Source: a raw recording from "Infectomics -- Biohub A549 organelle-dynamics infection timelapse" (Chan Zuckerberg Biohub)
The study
Live A549 human lung adenocarcinoma cells carrying fluorescent reporters are filmed on Mantis, a combined label-free and light-sheet microscope, under three conditions: uninfected, dengue virus (MOI 5) and Zika virus (MOI 5). With this marker there are 81 fields per condition, one well each (B2, B3, B4).

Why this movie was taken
It is one field of the uninfected control, well B2 (no virus or vehicle added), for comparison with the infected wells. It was not chosen for what it shows and may be uneventful. Left: fluorescence, green = CAAX-mScarlet (plasma membrane), magenta = H2B-IFP (nucleus). Right: label-free phase of the same field, one plane. 0.260 µm per pixel; 11 frames, 120 min apart, from 5 h to 25 h after the other wells were infected (taking the archive's 'hours post perturbation' as the first frame). The fluorescence is a projection that may not span the cells' whole depth, shown with gamma 0.7 and fixed contrast; the brightest parts can saturate. Bleaching, drift and focus are uncorrected. Events shorter than 2 h can be missed. Fields of one well can overlap, so they are not independent replicates.

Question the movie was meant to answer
How do the shape, membrane, nuclei, position and number of uninfected A549 cells behave over these 20 h, as a baseline for the infected wells?

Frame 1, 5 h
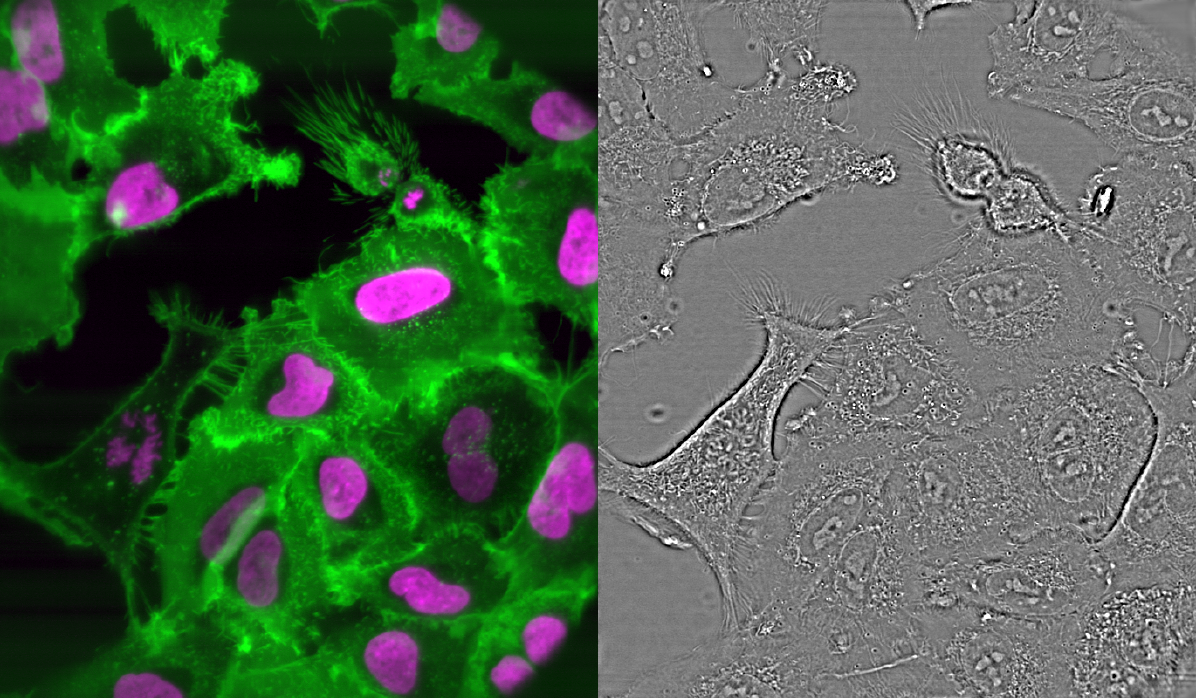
A549 cells are a lung adenocarcinoma line that grows as a flat, motile epithelial sheet. CAAX-mScarlet, anchored by its lipid tail to the inner face of the plasma membrane, outlines ruffles, filopodia and cell contacts, and also some internal vesicles. H2B-IFP sits in nucleosomes, so it reports nuclear shape and chromatin condensation, while phase shows nucleoli, granules and cell thickness. This uninfected well asks how much spreading, migration, division and death occurs without virus.

The population is subconfluent and proliferating. Most cells are in interphase, spread thin, with smooth or indented nuclei and clear nucleoli, and their membranes are richest in ruffles and filopodia at contacts and borders. An open gap offers them space to enter.

Two cells at the gap are in mitosis. One is in late anaphase or telophase: its two rounded halves are joined at a narrow waist, each holding a compact chromatin mass, and a fan of membrane fibres, probably retraction fibres, still marks its former footprint. The other has chromosomes condensed into a ring-like rosette, suggesting prometaphase; its concave sides and the fine tethers to its neighbour fit a cell beginning to pull in its margins. Intensity differs between nuclei, probably reflecting reporter expression and depth as well as chromatin state.

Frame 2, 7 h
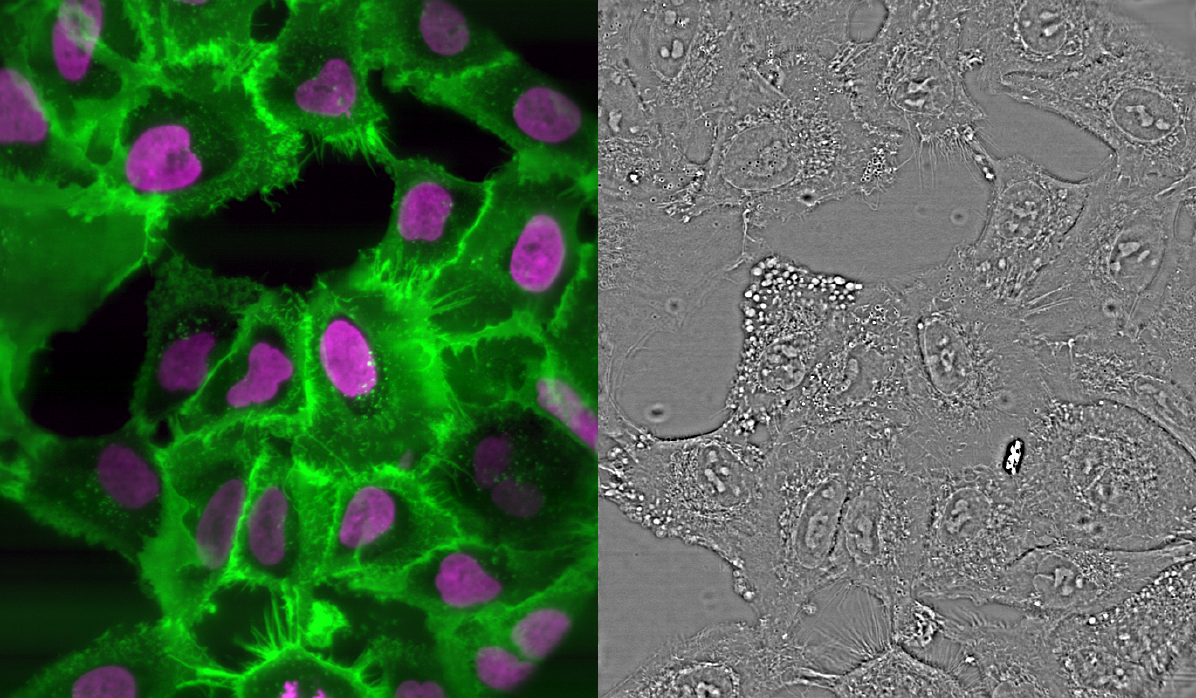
Both mitoses appear to have finished, and their daughters are flattening into the gap as interphase cells. The telophase pair has been replaced by two separated, spread cells on opposite sides of the remaining space, each with a decondensed nucleus and visible nucleoli; they are probably the two daughters. Where the rosette cell lay there are now two nuclei in neighbouring cells, supporting prometaphase. Metaphase, anaphase and cytokinesis all fell between frames.

These last two cells carry phase-bright beads along their free margins, perhaps blebs that persist while the cortex softens and membrane is redeployed for spreading; vacuoles are also possible. Spreading has broken the large gap into smaller openings.

The cell with the brightest H2B has shifted and its nucleus has turned nearly upright, so settled cells rearrange too. At the lower border another cell has condensed chromatin and a fan of fibres, probably retraction fibres, so division continues. No cell clearly died.

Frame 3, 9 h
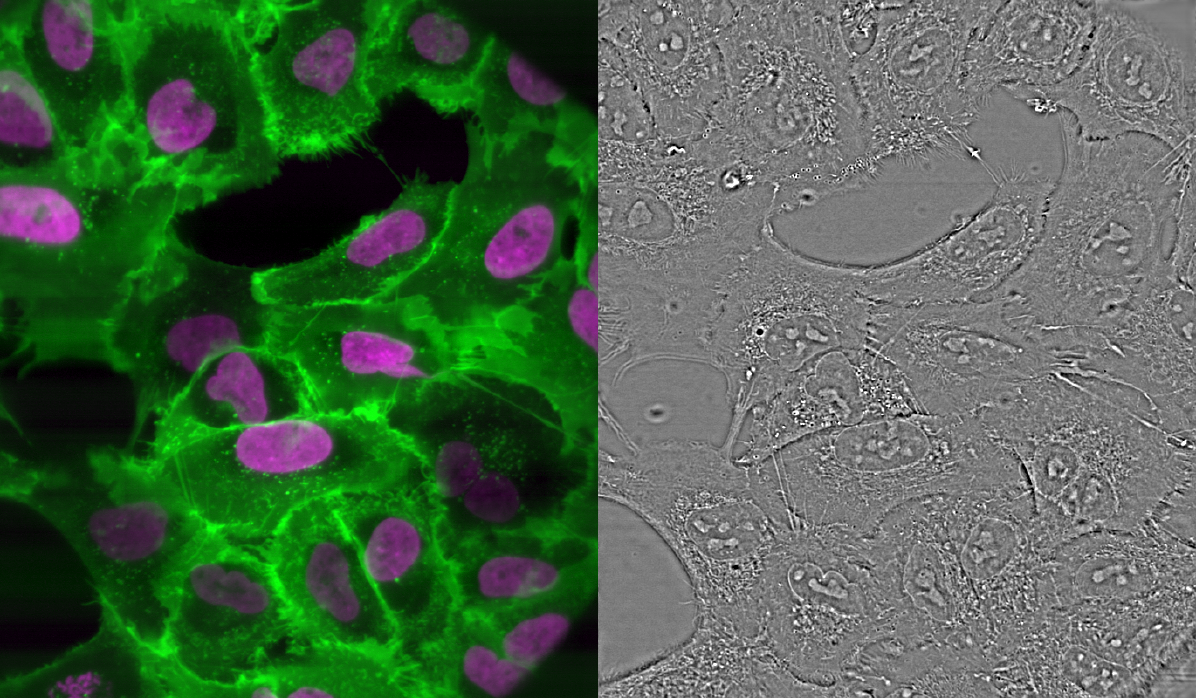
The cells are rearranging mainly by migration, sliding past one another, but total open area has hardly changed: the group below has spread over the lower opening while the upper openings have rejoined. The cell with the brightest H2B has probably moved down, its large oval nucleus turning nearly horizontal as it wedges against the indented-nucleus cell. Above it lies a nucleus drawn into a point that continues as a thin H2B thread, some 45 µm long, across the paired-nuclei cell to the field's edge. This cell probably migrated in from that side, where an elongated nucleus lay at 7 h. The thread may be a chromatin bridge to a sister nucleus, although traction on the nucleus could also draw chromatin out.

Division continues. The condensed cell at the lower border has given way to two smooth nuclei in a spread cell margin, so it has probably divided. At the lower-left border, a nucleus that was smooth at 7 h is now condensed clumps with no smooth outline, fitting late prophase or prometaphase.

The beaded daughter beside the gap has lost its phase-bright beads and has a thin, smooth margin, so the beads were transient, which fits post-mitotic blebbing but does not prove it. At the upper gap one cell has elongated along the border, its smooth concave edge suggesting cortical tension. The connection across this gap, which joins the two telophase daughters, has thinned to fine tethers. The dim paired nuclei stay together, suggesting a binucleate cell. No cell clearly died.

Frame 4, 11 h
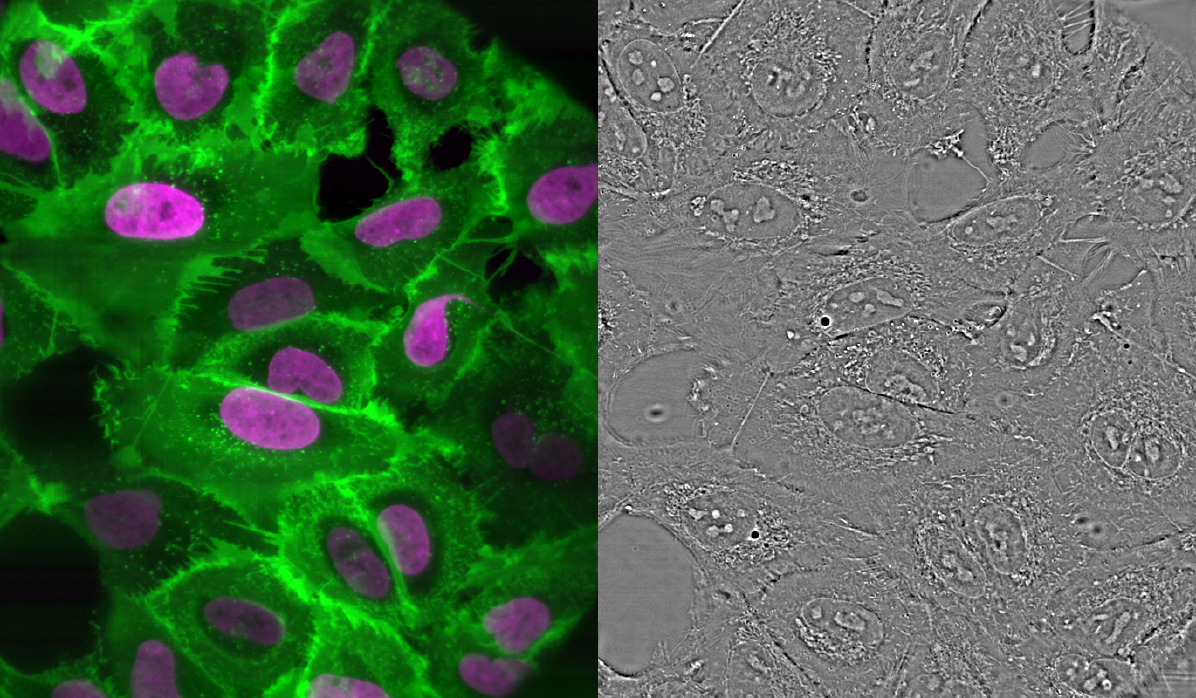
The sheet is closing its upper gap by migration, mainly through one cell. The large cell from the left border has moved its bright nucleus about one nuclear length inward and spread a broad, thin lamella over the gap's left half, probably driven by Rac- and Arp2/3-dependent actin polymerisation. Open area has fallen to roughly a third of its value at 9 h. Small openings remain, one crossed by a membrane tether. The cell bordering the gap has withdrawn its long left extension, while its nucleus barely moved. To its right, neighbours have pulled apart, leaving a new opening strung with fibres, so coverage is still being redistributed.

The pointed nucleus has rotated upright yet keeps a curved chromatin tail, which again thins into an H2B thread some 40 µm long that leaves the field. A thread this long, persisting while the nucleus turns and travels, favours a chromatin bridge to a sister nucleus, though traction on the nucleus is not excluded. The indented nucleus has rotated and become more compact, so that shape is partly reversible.

The paired dim nuclei have travelled together, strengthening the binucleate reading. At the lower-left border two smooth, similarly dim nuclei now lie where chromatin was clumped at 9 h; that cell has probably divided, though entry of a neighbour cannot be excluded at the field's edge. No cell clearly died.

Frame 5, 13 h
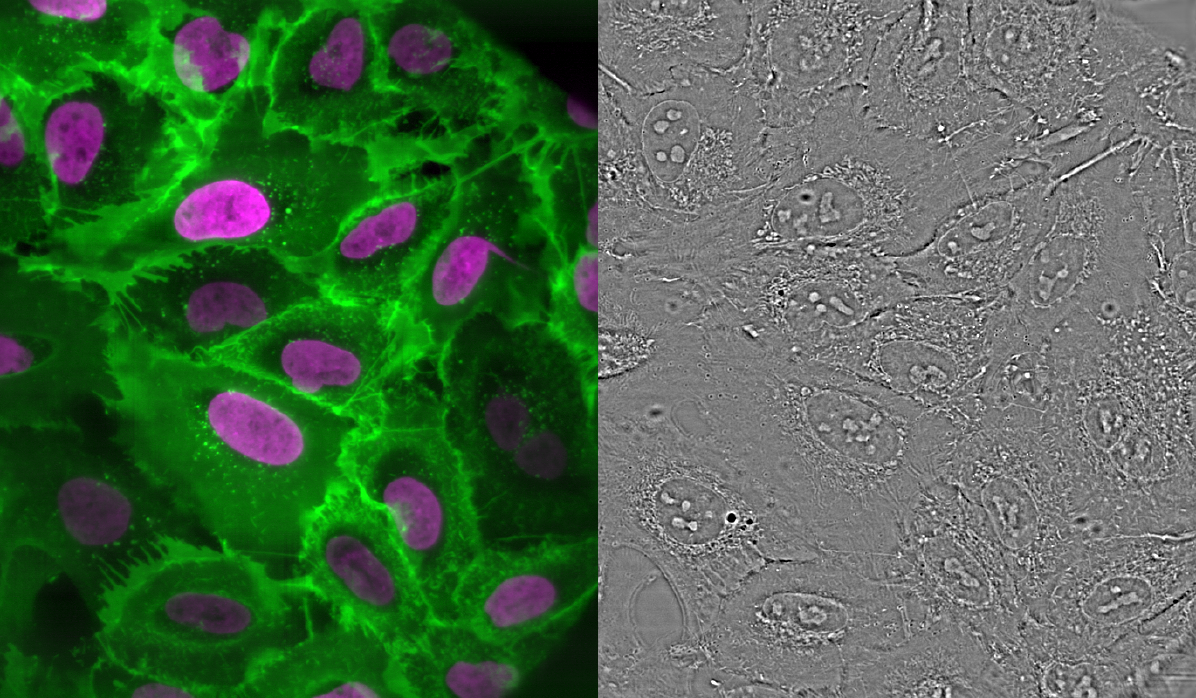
The sheet has nearly become confluent, chiefly because cells already present migrated and spread. The large bright-nucleus cell has advanced by roughly two-thirds of a nuclear length, and its thin lamella now fills the upper gap up to its neighbours. At the left border, another cell has brought a nucleus into view and covered the middle opening with a thin, dim sheet; only a smaller lower-left opening clearly remains. To the right, membrane covers most of the new opening, though straight fibres, probably under tension, still span the border.

The tailed nucleus has moved up toward those fibres and keeps its chromatin tail, now straighter. The tail tapers into an H2B thread that runs toward another nucleus at the field's edge. That course is what a chromatin bridge between sister nuclei would show, although a link to that nucleus is not resolved and pulling on a single nucleus remains possible. The indented nucleus has largely filled its notch, leaving a small lobe, while the dim nucleus above has acquired an indentation, so these shapes change as cells press and shift. The dim paired nuclei remain together. No mitosis or death is visible.

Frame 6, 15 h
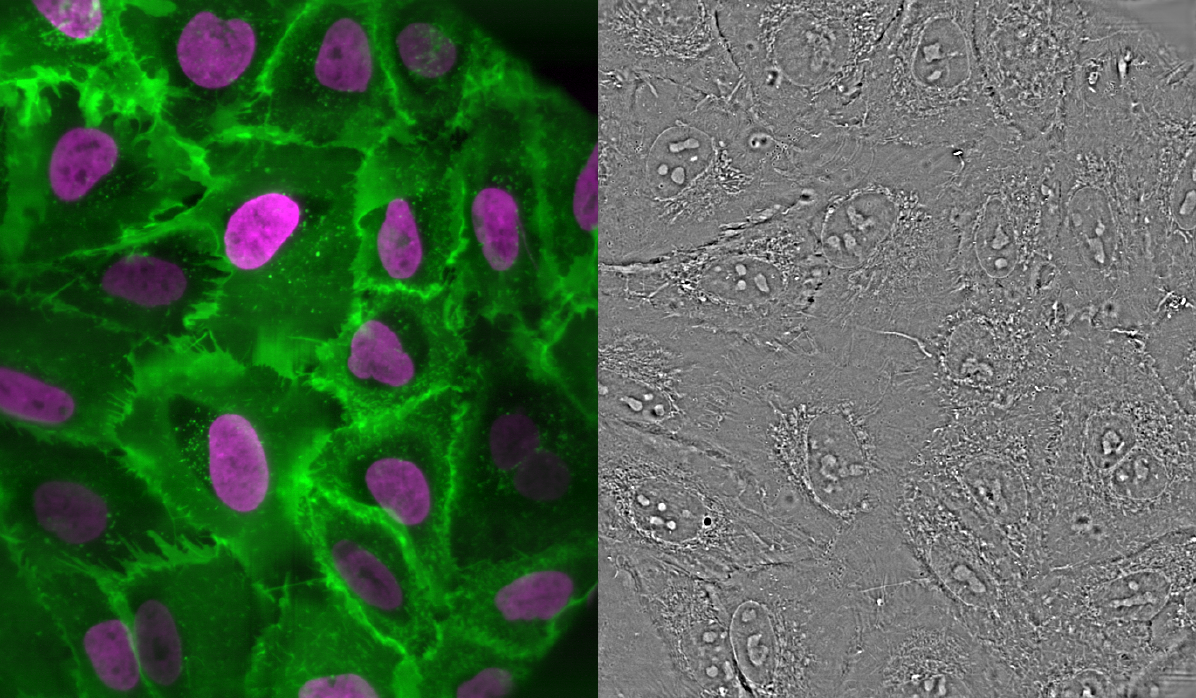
The sheet has become essentially confluent, yet its cells still exchange neighbours, so contact has not stopped migration. The bright-nucleus cell drove the main rearrangement: its nucleus advanced and tilted while its lamella extended downward between the dim-nucleus cell and the lobed-nucleus cell. These two moved apart, the dim one by about a nuclear length to the left, leaving a comb of membrane spikes on its right margin that are probably retraction fibres. Whether the newcomer pushed them apart or filled space they vacated cannot be told at this sampling.

The tailed nucleus has turned upright and its broad tail has gone, but a thin H2B thread still leaves its flank and now sweeps backward as the cell advances. The straight fibres nearby have disappeared. The loss of the broad point fits a change in traction, whereas the surviving thread is better explained by a persistent chromatin link, probably a bridge, than by fibre tension alone. The dim nucleus has lost its indentation while the lobed one has deepened its notch again, so these shapes remain reversible.

At lower left, cells have covered the last clear opening. Two nuclei now lie side by side there across a membrane boundary; their unequal H2B signal favours migration over division. No mitosis or death is visible.

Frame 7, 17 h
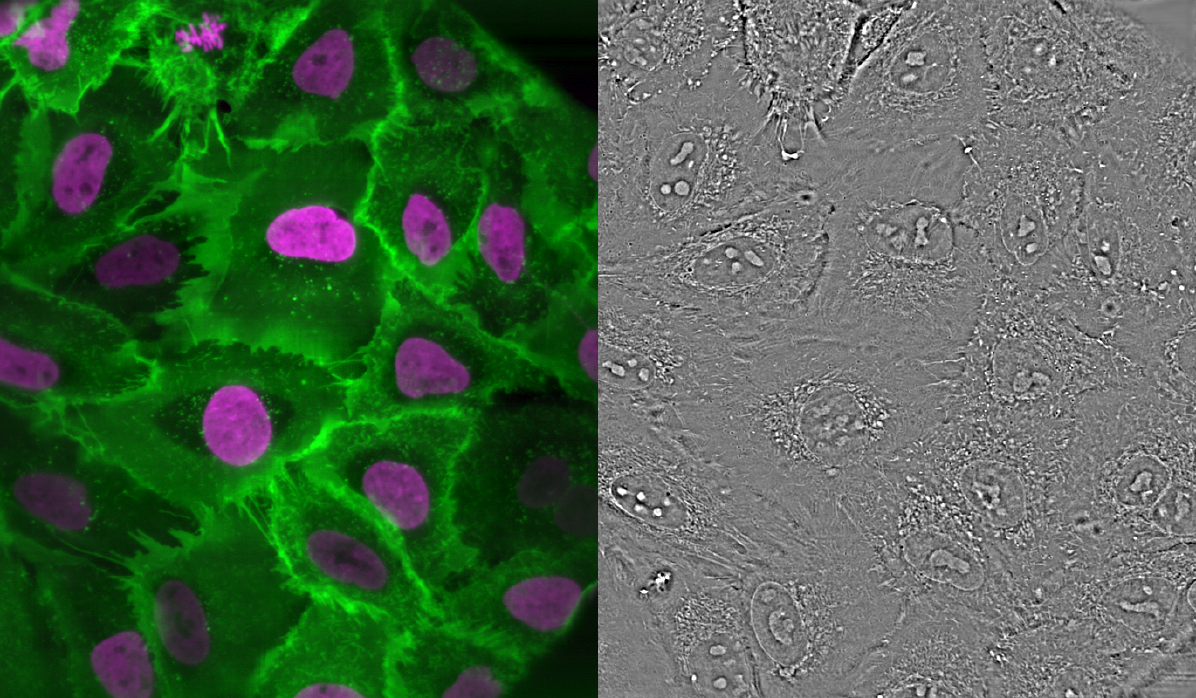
Division continues in the confluent sheet: the cell at the upper border, whose large nucleus was still decondensed at 15 h, has entered mitosis. Its H2B is now packed into a ragged bar with projecting chromosome arms, which fits late prometaphase or early metaphase. Its membrane has drawn in to a crowded, spiky body, leaving branched fibres, probably retraction fibres, and a small opening at its edge. In other cells, Cdk1 activity drives both condensation and cortical contraction. Contact has therefore not blocked mitosis, although this cell may have committed to it earlier.

The bright-nucleus cell keeps moving right, its nucleus now horizontal and notched on the side facing its neighbour. Its left side borders the dim-nucleus cell along a bright, serrated band, probably overlapping membranes. The lobed nucleus has moved right and smoothed, while the nucleus below the bright one has moved up and rounded; these differing directions argue against stage drift.

The lower-left nuclei have moved apart, consistent with separate cells, while the dim pair still travels together. No death is evident.

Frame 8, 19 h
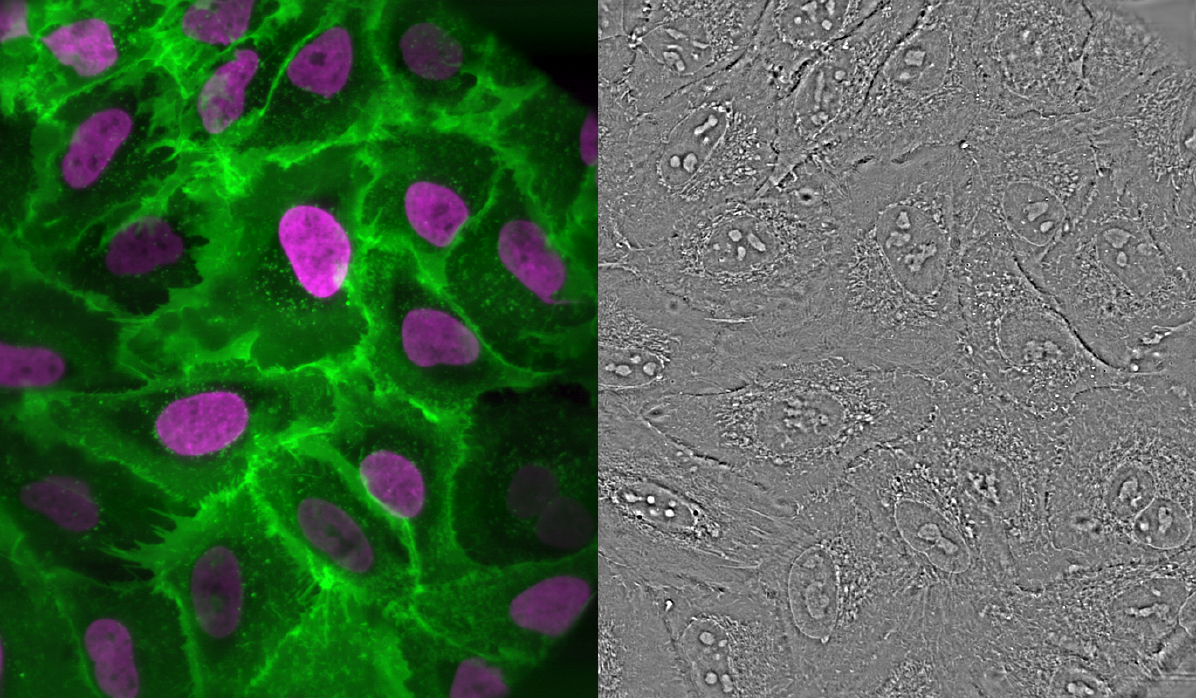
The dividing cell at the upper border has probably completed mitosis. Its condensed chromosome bar is gone, and two nuclei with decondensed chromatin and nucleoli now lie where it stood, probably its daughters, although anaphase and cytokinesis fell between frames. Their borders are spread and ruffled, and the small opening beside them has closed, so division here adds a cell without leaving a lasting breach.

The confluent sheet keeps rearranging. The lobed-nucleus cell has pushed upward between the bright-nucleus cell and the cells to its right, whose two nuclei have separated; its right border is now long and straight, suggesting tension. The bright nucleus has turned upright and lost its notch with little net travel, while membrane puncta cluster beside it, perhaps endosomes or Golgi-derived carriers. Its lower lamella has become scalloped, suggesting partial withdrawal of overlapping membrane. The cell below has shifted left and its nucleus has turned horizontal.

The dim pair remains together, and no death is evident.

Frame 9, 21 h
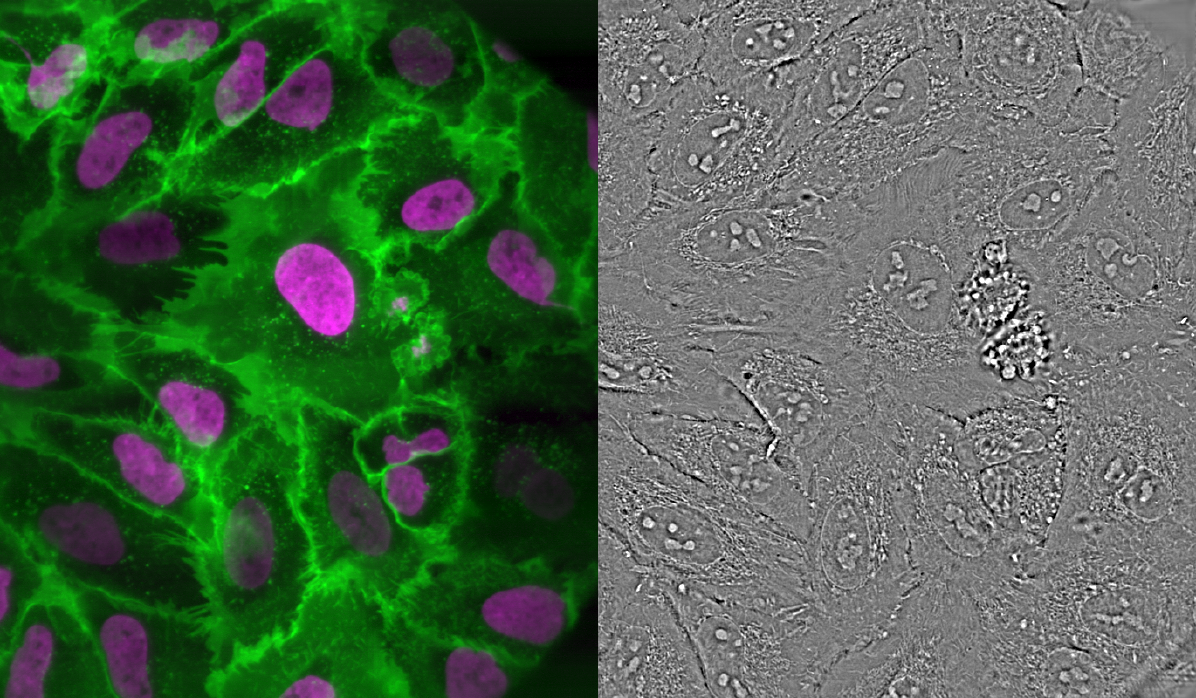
The sheet is adding cells in a burst: three have probably divided since 19 h. The lobed-nucleus cell, spread beside the bright nucleus at 19 h, has been replaced by two heavily blebbed, phase-granular bodies lying side by side. Each holds a single compact H2B clump that peaks brighter than the parent nucleus, and the two clumps are nearly equal in area, about 30 µm², close to those of the telophase pair at 5 h. This fits late cytokinesis, when a contractile cortex often blebs. Their summed H2B is only about a fifth of the parent's, probably because rounded daughters rise partly out of the projection. Apoptosis can also give blebs and condensed chromatin, and this frame alone cannot exclude it, but two matched bodies with one clump each favour division. Neighbouring membrane already surrounds them without a lasting gap.

The other two divisions fell between frames. The large nucleus below the bright one is replaced by two smaller ones with a new phase-bright boundary between them. Farther right, one oval nucleus has given way to two small nuclei across a membrane, one of them dumbbell-shaped, perhaps from squeezing or irregular reassembly after mitosis.

The dim-nucleus cell's comb-like margin has lengthened against the bright-nucleus cell's lamella, so that contact is still being remodelled. The dim pair stays together, and no death is established.

